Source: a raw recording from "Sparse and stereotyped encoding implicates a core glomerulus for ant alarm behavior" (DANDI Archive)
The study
The authors image odour-evoked calcium signals in the antennal lobe, the brain's first smell centre, of living clonal raider ants (Ooceraea biroi). They ask how alarm pheromones are represented across its glomeruli, and how alike this is between individuals. Alarm pheromones, general odorants and a paraffin oil control were given in separate recordings.

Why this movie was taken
It is one of many in the unilateral alarm pheromone set, not chosen for what it shows. A worker 91-98 days into adulthood expresses GCaMP6s (brighter when calcium rises) in olfactory sensory neurons, whose axons end in the glomeruli. 12% 4-methyl-3-hexanol is given from 2.3 to 7.3 s. Right antennal lobe; up is lateral, right is anterior, though the picture may be rotated or mirrored. Two-photon maximum projection of 8 planes, 15 µm apart, 35-140 µm deep, so depth is lost; 40 volumes, about 1.2 s apart, 0 to 47.18 s; 0.385 µm per pixel. Left: fluorescence, dim planes brightened. Right: largest dF/F among the planes against the first two volumes, on a fixed scale; falls are not shown. Sideways movement was corrected, but remaining movement or depth drift can cause speckle, patches or bright edges there.

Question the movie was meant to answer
Does fluorescence in the antennal lobe change around the odour pulse and, if so, where, when and for how long?

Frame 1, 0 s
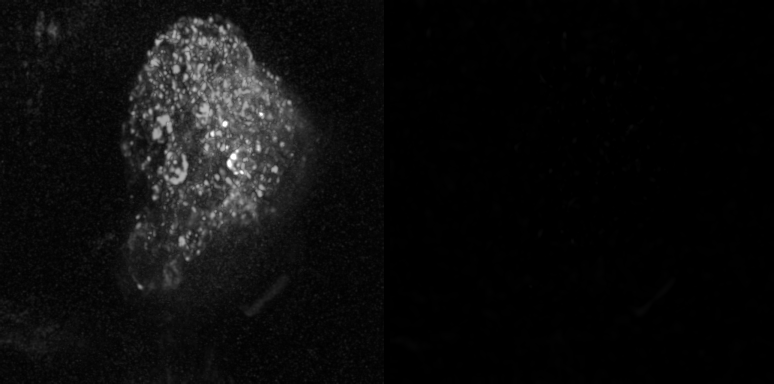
The antennal lobe is resting before odour arrives, its sensory axon terminals holding the GCaMP6s fluorescence that later change will be measured against. Each olfactory sensory neuron in the antenna typically expresses one main odorant receptor alongside the co-receptor Orco, and sends its axon to a glomerulus shared by neurons of the same type; clonal raider ants have about 500 glomeruli. When an odorant opens the receptor channels, spikes travel to the terminals and calcium enters through voltage-gated channels, driving transmitter release onto projection neurons and local interneurons. Because GCaMP6s is in the sensory neurons, it reports this input rather than the lobe's output. The pulse of 4-methyl-3-hexanol, an alarm pheromone, will test which glomeruli receive that input and for how long.

The labelled axons fill a compact lobe that stands out from nearly dark surrounding tissue, with a narrower extension at one end. Its many bright grains and a few larger curved bodies are probably dense terminals, indicator aggregates or autofluorescent granules in this old worker, so resting brightness alone does not indicate activity. The near-blank dF/F map is expected, since this volume is part of its own baseline; it cannot rule out steady spontaneous firing.

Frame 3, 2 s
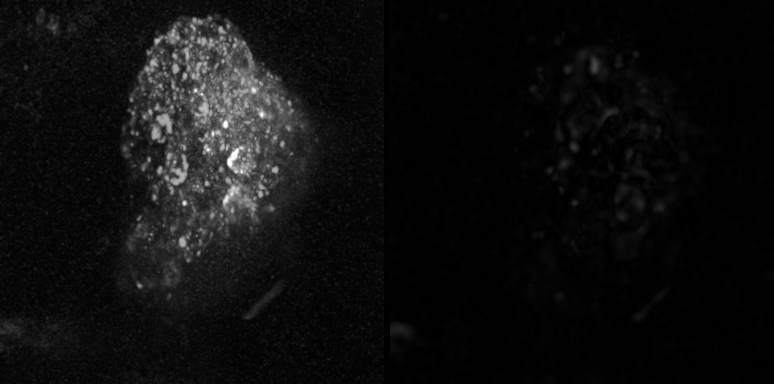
The lobe shows no clear odour response yet; this volume falls almost exactly on pulse onset, when 4-methyl-3-hexanol has had little or no time to reach the antenna, open receptors and load the terminals with calcium. The faint rises in dF/F are scattered over much of the lobe as spots, streaks and partial outlines. They also appear beyond it, on a rod-shaped structure and a patch in the surrounding tissue. In the fluorescence, individual grains sharpen, fade or appear, and the flank beside the bright crescent-shaped body changes texture. Tissue shifting slightly in depth, perhaps from the ant's muscles or haemolymph pulsation, explains this better than glomerular input.

One rounded, roughly glomerulus-sized area near the crescent-shaped body brightens weakly, mostly around its rim. It could be the first calcium entry in one glomerulus, but a rim pattern also fits movement. A real response should fill in and grow over the next volumes.

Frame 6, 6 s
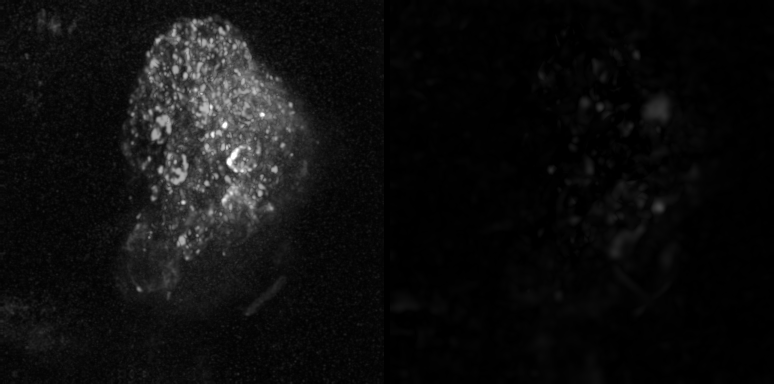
Odour input may have reached one or two glomeruli during the pulse, but neither has yet given a sustained response. The rounded area beside the crescent-shaped body, faint at pulse onset, strengthened by 4 s, weakened by 5 s and had lost its ring by 6 s, with the odour still on. Its terminals could have taken in calcium briefly as receptors opened and then adapted, or as local inhibition, known from other insects, cut their calcium entry. But its rise stayed strongest around the rim, and the rod outside the lobe dimmed and returned over the same volumes, so a shift in depth could explain much of it.

At 6 s a different, glomerulus-sized area near the lobe's anterior edge brightens. It fills smoothly rather than outlining a rim, which makes it the better candidate for calcium entering the terminals of one receptor type. With only one volume, it still needs to persist. Most of the lobe shows only speckle, so there is no broad recruitment.

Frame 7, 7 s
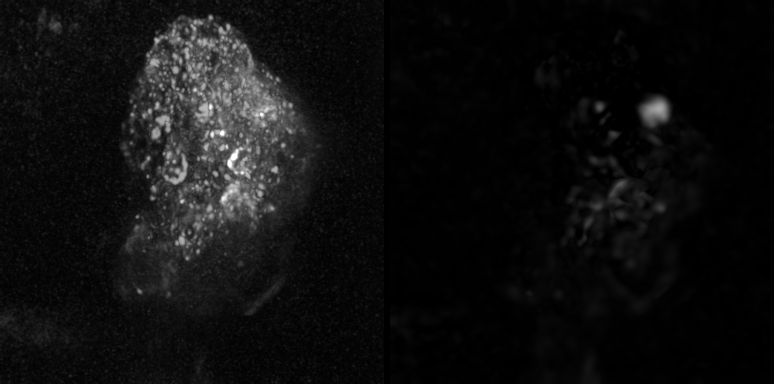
One glomerulus near the lobe's anterior edge is now receiving strong odour input, as its sensory axon terminals load with calcium in the last moments of the pulse. The area that was faint at 6 s has brightened several-fold in the same place and fills as a compact, sharply bounded patch, as expected if axons of one receptor type are firing together. Its neighbours stay dark, so a depth shift is now an unlikely explanation.

The rise comes about 4 s after nominal pulse onset, far longer than receptor opening or spike conduction needs. Probably the odour reached the antenna late or built up slowly to this receptor's threshold; GCaMP6s kinetics would add only a little delay.

The area beside the crescent-shaped body regains only a partial rim, among streaks and speckle. Its coming and going now favours movement over the brief, adapting response suggested earlier. Input to the lobe looks sparse so far.

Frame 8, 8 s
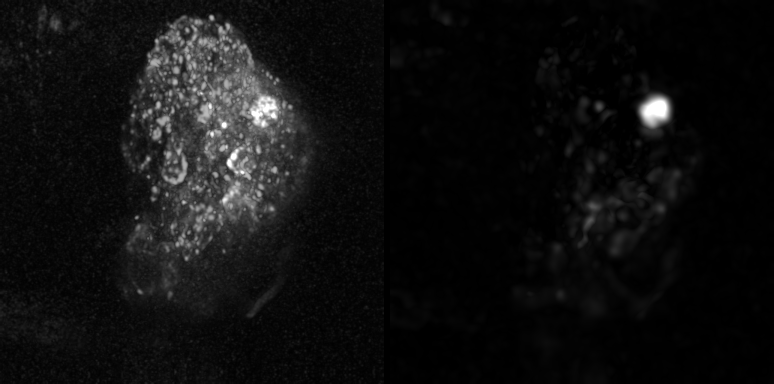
The same anterior glomerulus is still gaining calcium about a second after the pulse ended. Its dF/F climbs to the top of the display scale, so the true size of the rise is hidden. It now also stands out in the fluorescence itself as a tight cluster of bright grains, probably swellings of many axons of one receptor type loading together. Odour lingering at the antenna probably keeps receptors open, while slow GCaMP6s kinetics add to the lag; late odour arrival, suggested earlier, would also fit.

The patch keeps its outline and does not spread, so strong input stays within one glomerulus. A faint crescent now touches its medial edge, either a weakly driven neighbour or blur from the bright one. A band of dim patches has also risen along the lobe's medial flank since 6 s, to a dF/F of about 35% on average, with the granular tissue there brighter in the fluorescence too. These could be further glomeruli with weak input, but they lie among moving tissue and must persist to count. The rim beside the crescent-shaped body has faded again, further favouring movement there.

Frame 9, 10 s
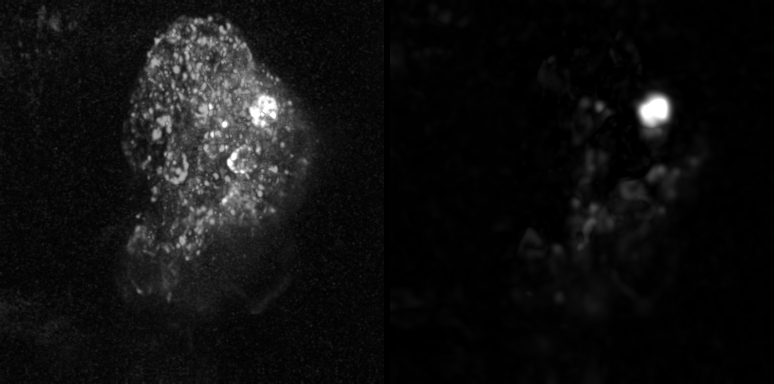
The anterior glomerulus is holding its strong calcium load and probably still gaining, more than 2 s after the pulse ended. Its dF/F stays at the top of the scale and saturation now covers more of the same patch, while its grains remain bright in the fluorescence. Clearance of calcium and the slow decay of GCaMP6s could hold the signal up, but a continued rise would need fresh spikes, probably from odour lingering at the antenna.

The faint crescent on its medial edge has grown and shows some structure of its own, which favours a weakly driven neighbouring glomerulus over blur, though the two are still touching.

The dim patches along the medial flank persist at about a tenth of the glomerulus's signal, in the fluorescence as well as dF/F, which makes weak odour input to a few more glomeruli plausible. A small smooth patch beside the crescent-shaped body has roughly doubled. The rod outside the lobe has dimmed over the same interval, so the tissue has probably shifted in depth again and these weak rises remain uncertain. Strong input is still confined to one glomerulus.

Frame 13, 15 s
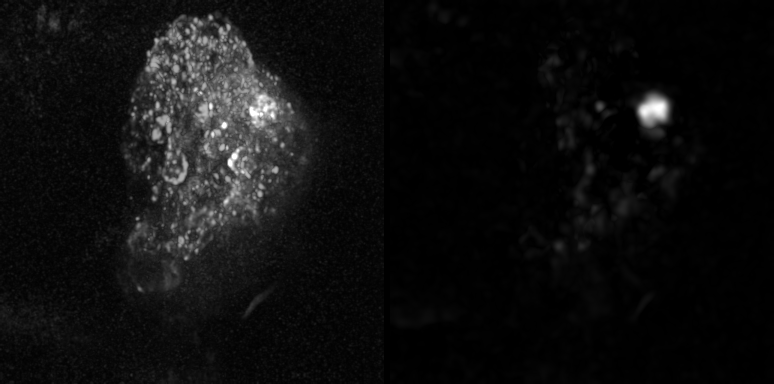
The anterior glomerulus has passed its peak and is slowly recovering, as its axon terminals clear calcium faster than new spikes bring it in. Its dF/F stays broadly saturated until about 11 s, then the saturated core shrinks to a remnant, and at 15 s a strong signal remains more than 7 s after the pulse ended. Such a slow fall probably reflects lingering odour or continued receptor firing, along with calcium extrusion and the slow decay of GCaMP6s. As saturation recedes, the glomerulus shows brighter lobes around a medial notch, perhaps because its terminals carry unequal calcium loads.

The weak medial crescent persists but dims by about a third, keeping a second, faintly driven glomerulus plausible. The patches along the medial flank are also still there at 12 and 13 s, then fall to about half by 15 s. A rise and fall that roughly follow the glomerulus suggest weak odour input to a few more glomeruli.

Movement still blurs that reading. The ring beside the crescent-shaped body weakens at 11 s, returns at 12 and 13 s and is lost at 15 s, while the rod outside the lobe does roughly the reverse. Strong odour input has not spread beyond one glomerulus.

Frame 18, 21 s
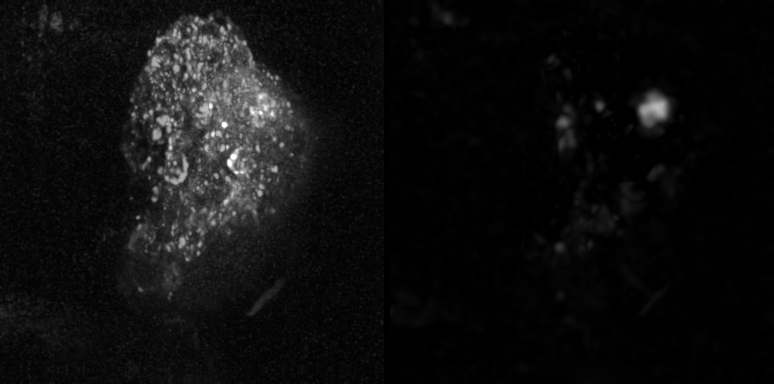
The anterior glomerulus keeps recovering slowly and smoothly as its axon terminals shed calcium. The last of it leaves saturation at about 16 s, and at 21 s its dF/F is still near 170%, by far the strongest signal in the lobe about 13 s after the pulse ended. In mouse sensory neurons GCaMP6s decays with a time constant near 0.7 s after a spike (PMC5898788), so the indicator alone is unlikely to hold it up. Lingering odour, receptors slow to switch off or slow calcium clearance are more likely, but this movie cannot separate them.

The medial crescent has almost gone, falling proportionally a little faster than its bright neighbour. Pure blur should fade in step, so this modestly favours a weakly driven glomerulus losing its input first, though a depth shift could do the same. The medial-flank patches have also faded to faint traces.

A two-part patch appears at 19 to 21 s near the bright bodies on the posterior side. It comes very late and the rod outside the lobe sharpens again over the same volumes, so movement is likelier than delayed odour input. The ring beside the crescent-shaped body returned only at 16 s, again fitting movement.

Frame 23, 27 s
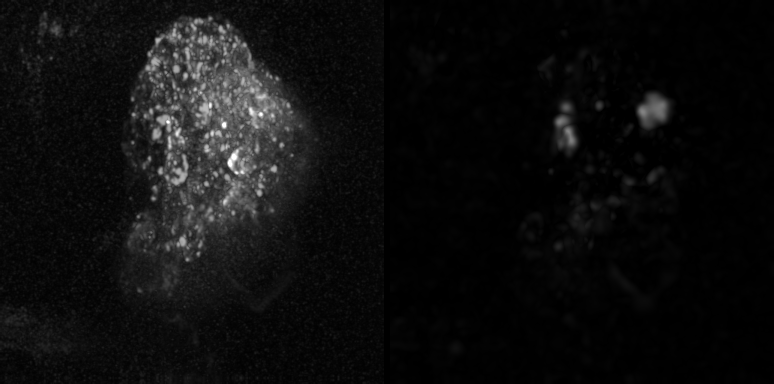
The anterior glomerulus keeps shedding calcium, and its dF/F falls gradually from 21 to 27 s without changing outline. Nearly 20 s after the pulse its terminals are still clearly above baseline, so recovery remains slow. The fading patch shows several lobes, consistent with uneven calcium among terminals or with bright grains shifting slightly. The medial crescent is now essentially gone.

The posterior patch strengthens until about 23 to 24 s and then holds, approaching the anterior glomerulus by 27 s. The rod outside the lobe softens after 21 s, sharpens once at 25 s and softens again, and the ringed body beside the crescent-shaped body flashes at 23 s, while this patch stays steady. The rapid movement I favoured earlier therefore does not explain it well. Slow drift still could: the patch is elongated and striped, follows the bright curved bodies, and those bodies look different in the fluorescence. A late, sustained calcium rise is possible, but its delay and shape do not resemble the anterior glomerulus's odour response.

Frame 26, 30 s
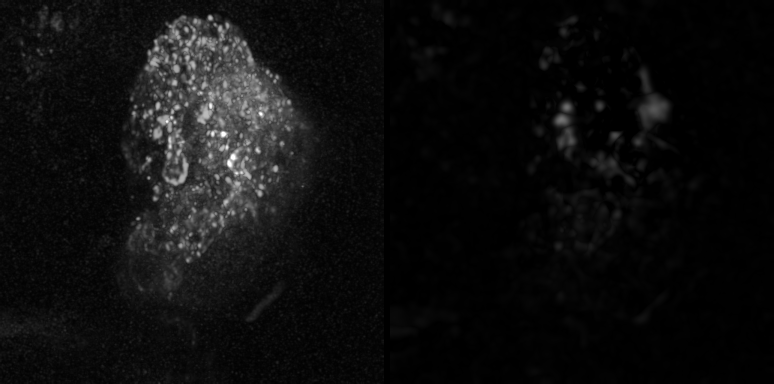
The anterior glomerulus is still shedding calcium, more than 22 s after the pulse, but from 29 s the lobe also shifts in depth, so its last drop cannot be read as clearance alone. Its dF/F falls by about a sixth to 29 s with its lobes intact. At 30 s it loses a further quarter in one volume and blurs, as expected if its terminals have partly left the sampled planes.

The shift shows in the anatomy: the crescent-shaped body loses its curve, the U-shaped body on the posterior side sharpens, and the rod outside the lobe changes too. In the same volumes, streaks and a branched patch appear in dF/F around the glomerulus and near the crescent-shaped body. They may be axon bundles or other fibres moving into view, and are unlikely to be new odour input.

The posterior patch changes unevenly: its striped part fades by more than a third while a compact grain at its lateral end brightens. Opposite changes in adjacent spots favour slow drift over a late calcium rise shared by one glomerulus.

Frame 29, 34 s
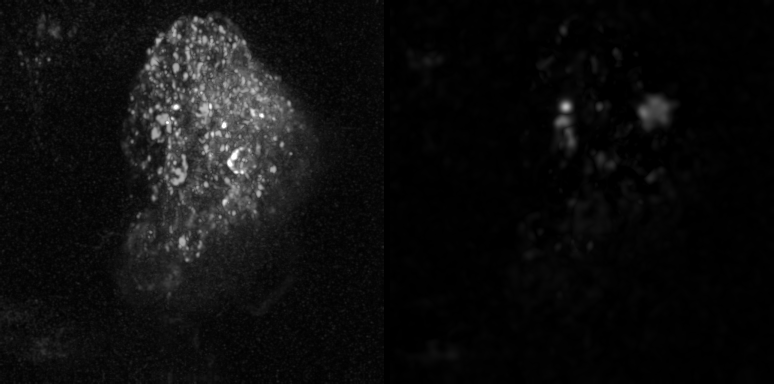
The anterior glomerulus still holds some of its odour-evoked calcium about 27 s after the pulse, and its terminals clear little more over these 4 s. Its dF/F stays in the same patch at roughly the 30 s level, and its lobes are sharp again by 34 s. The abrupt dimming and blur at 30 s were therefore at least partly depth movement. Such a long tail probably reflects lingering odour, slow receptor shut-off or slow calcium clearance, as before.

The tissue has partly moved back: the crescent-shaped body regains its smooth curve by 33 to 34 s. The streaks and strip beside the glomerulus are mostly gone at 31 s, some return at 33 s and they fade again at 34 s, so they were not sustained odour input.

The posterior patch now has the brightest spot in the lobe, but it coincides with a single compact grain that sharpens in the fluorescence from 31 s. A grain drifting into a sampled plane explains this better than a glomerulus taking in calcium.

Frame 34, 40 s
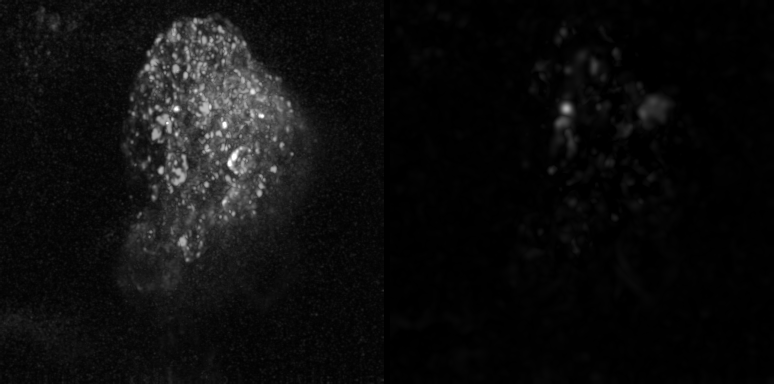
The anterior glomerulus resumes its slow recovery after the near-plateau at 30 to 34 s, as its terminals go on shedding calcium. Its dF/F slips at 35 s and falls by about 40% in all to a dim patch by 40 s, in the same place and still above its surroundings about 33 s after the pulse. Its lobes soften at 40 s while speckle spreads through the lateral part of the lobe, so some of the last drop is probably depth movement. The response has therefore outlasted the 5 s pulse several-fold, and return to baseline has not yet been seen.

A small patch on its posteromedial side is clearest at 40 s, but it flickers faintly in earlier volumes and is absent in others, so it is not yet a second responding glomerulus.

The posterior grain barely changes while the glomerulus fades, and the striped bodies beside it fade more modestly. That lack of shared decay in the grain further supports displaced bright material over odour-evoked calcium.

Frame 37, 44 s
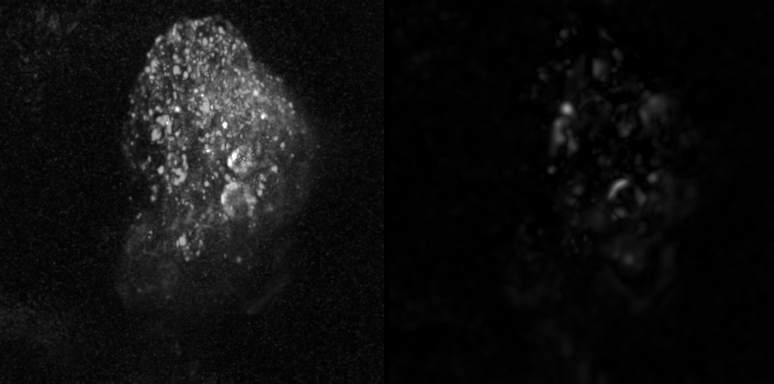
The anterior glomerulus is close to baseline but not there: its terminals still hold a faint calcium signal about 36 s after the pulse. Its dF/F dims further from 40 to 42 s and changes little at 44 s, while its lobes and edge soften, so clearance and depth movement are now hard to separate.

At 44 s the lobe clearly shifts in depth. A rounded body with a bright rim appears within one volume just medial to the crescent-shaped body, in the fluorescence as well as dF/F. Faint, broad rises appear along the anteromedial flank in the same volume, and the rod outside the lobe had sharpened at 41 s and faded again. Tissue entering a sampled plane explains this better than new odour input. The body lies about where the earlier ring came and went, which further supports movement there.

The small patch posteromedial to the glomerulus persists and strengthens, but as an uneven outline while the odour response fades, so drift remains likelier than a second response.

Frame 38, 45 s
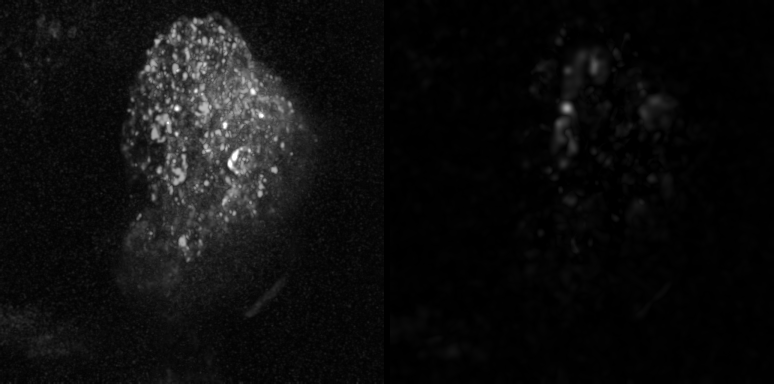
The anterior glomerulus still holds a small residue of its odour-evoked calcium about 38 s after the pulse, with no measurable clearance in this step. Its dF/F stays at much the same level in the same place, and its lobes are slightly more distinct again, so part of the softening over the last volumes was depth movement rather than calcium loss.

The rounded body medial to the crescent-shaped body vanishes within one volume from both the fluorescence and dF/F, while the rod outside the lobe sharpens. The faint anteromedial rises go with it. This confirms tissue passing through a sampled plane, not late odour input. The small patch posteromedial to the glomerulus also loses its outline, which weakens it further as a second response.

Elongated, smooth rises near the lateral end of the lobe strengthen in the same volume, so they are probably displaced tissue too. The posterior grain and striped bodies remain steady.

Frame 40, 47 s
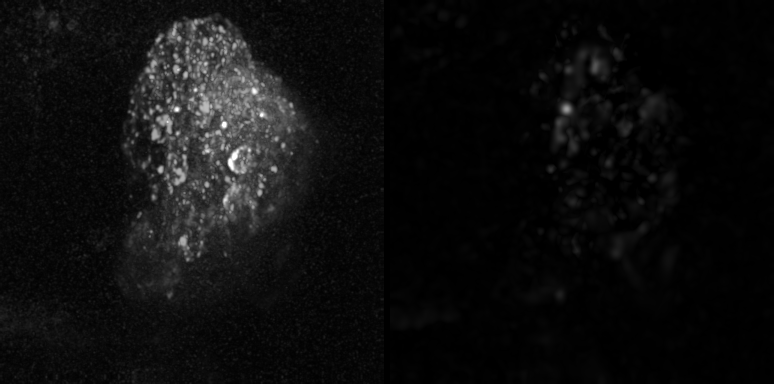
The anterior glomerulus ends the recording close to baseline, with a faint trace of its odour-evoked calcium left about 40 s after the pulse. Its dF/F falls slightly at 46 s and again at 47 s, to about 30%, as its lobes blur into one dim patch. Depth movement returns at 47 s, when the rod outside the lobe vanishes, so this last drop is not clean clearance.

Speckle spreads through the lobe in the same volume, and faint streaks fan out along its medial edge. These are probably fibres or other tissue entering a sampled plane. The small patch posteromedial to the glomerulus returns, more filled than before, so it remains unresolved, although its lateness argues against odour input. The posterior grain persists.

Overall, 4-methyl-3-hexanol clearly drove one glomerulus, from about 6 s, with saturation in at least part of it from 8 to 16 s hiding the true peak, then a decay lasting over 30 s. The dim medial-flank patches at about 7 to 13 s may be a few more, weakly driven glomeruli. Other weak or falling responses could have been missed.

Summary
Olfactory sensory neurons carry odour information from the antenna to the antennal lobe, where axons with the same receptor type typically converge on one glomerulus. Spikes let calcium into their terminals, so GCaMP6s here reports input to the lobe. Before and at pulse onset (0 to 2 s) no clear response is visible. During the pulse of 4-methyl-3-hexanol, one glomerulus near the anterior edge brightens faintly at 6 s and strongly at 7 s. Its terminals keep loading after the pulse ends: dF/F reaches the top of the scale by 8 s, is most widely saturated at 10 to 11 s and leaves saturation only after 16 s, while its grains light up in the fluorescence. Calcium then falls slowly; dF/F is still about 170% at 21 s, about 50% at 40 s and only a trace at 47 s. Dim patches along the medial flank rise at 7 to 8 s and fade by about 15 s, probably weak input to a few other glomeruli. The rest of the lobe shows mostly speckle, rims and streaks that come and go with depth shifts, plus a late posterior patch, probably also displaced tissue.

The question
Yes: fluorescence rises in one anterior glomerulus, from about 6 s, nearly 4 s after nominal pulse onset. At least part of it saturates the dF/F scale from 8 to 16 s, and it declines for over 30 s, leaving a faint residue at 47 s. The dark map at 0 s, the compact bright patch at 8 s, its intact but dimmer form at 21 s and its remnant at 40 s show this best. A repeat recording of the same ant and odour shows the same glomerulus with the same onset and slow fall, and it stays silent to 6-methyl-5-hepten-2-one, so the response is odour-specific between these two and not movement. For this glomerulus the answer is clear for place and approximate onset, but partial for duration and size, because saturation hides the peak and drift blurs the end. For the whole lobe it is partial: weak responses mix with movement, falls are not displayed, and no paraffin oil control was compared. Sparse input fits other work, in which only a few of the roughly 500 glomeruli respond to this species' own alarm pheromones (PMC11265976).

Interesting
1. The glomerulus responds late and recovers over tens of seconds, in this recording and its repeat. Two other ants given the same odour also respond late, so delivery probably causes much of the delay. The slow fall could be lingering odour, or receptors or terminals that recover slowly. The time course is fairly certain, the cause of the tail unknown. Measuring odour at the antenna with a photoionisation detector, while recording antennal spikes, would separate these.

2. A faint crescent on the glomerulus's medial edge (8 to about 21 s) and dim patches along the medial flank (7 to about 15 s) may be glomeruli with lower sensitivity. Similar rises recur in the repeat and are absent with 6-methyl-5-hepten-2-one, which favours odour input. Blur could still explain the crescent, and odour-triggered movement the patches, so confidence is moderate for the patches and low for the crescent. Unprojected planes, finer depth steps and a concentration series would test this.

3. Within the glomerulus, the signal forms unequal lobes around a medial notch, visible at 15 to 21 s. Axons may cluster by antennal origin or differ in calcium entry, or indicator may simply be unevenly packed. I am confident of the pattern, not its meaning. Repeated trials, stimulation of different antennal regions and a calcium-insensitive co-label would help.

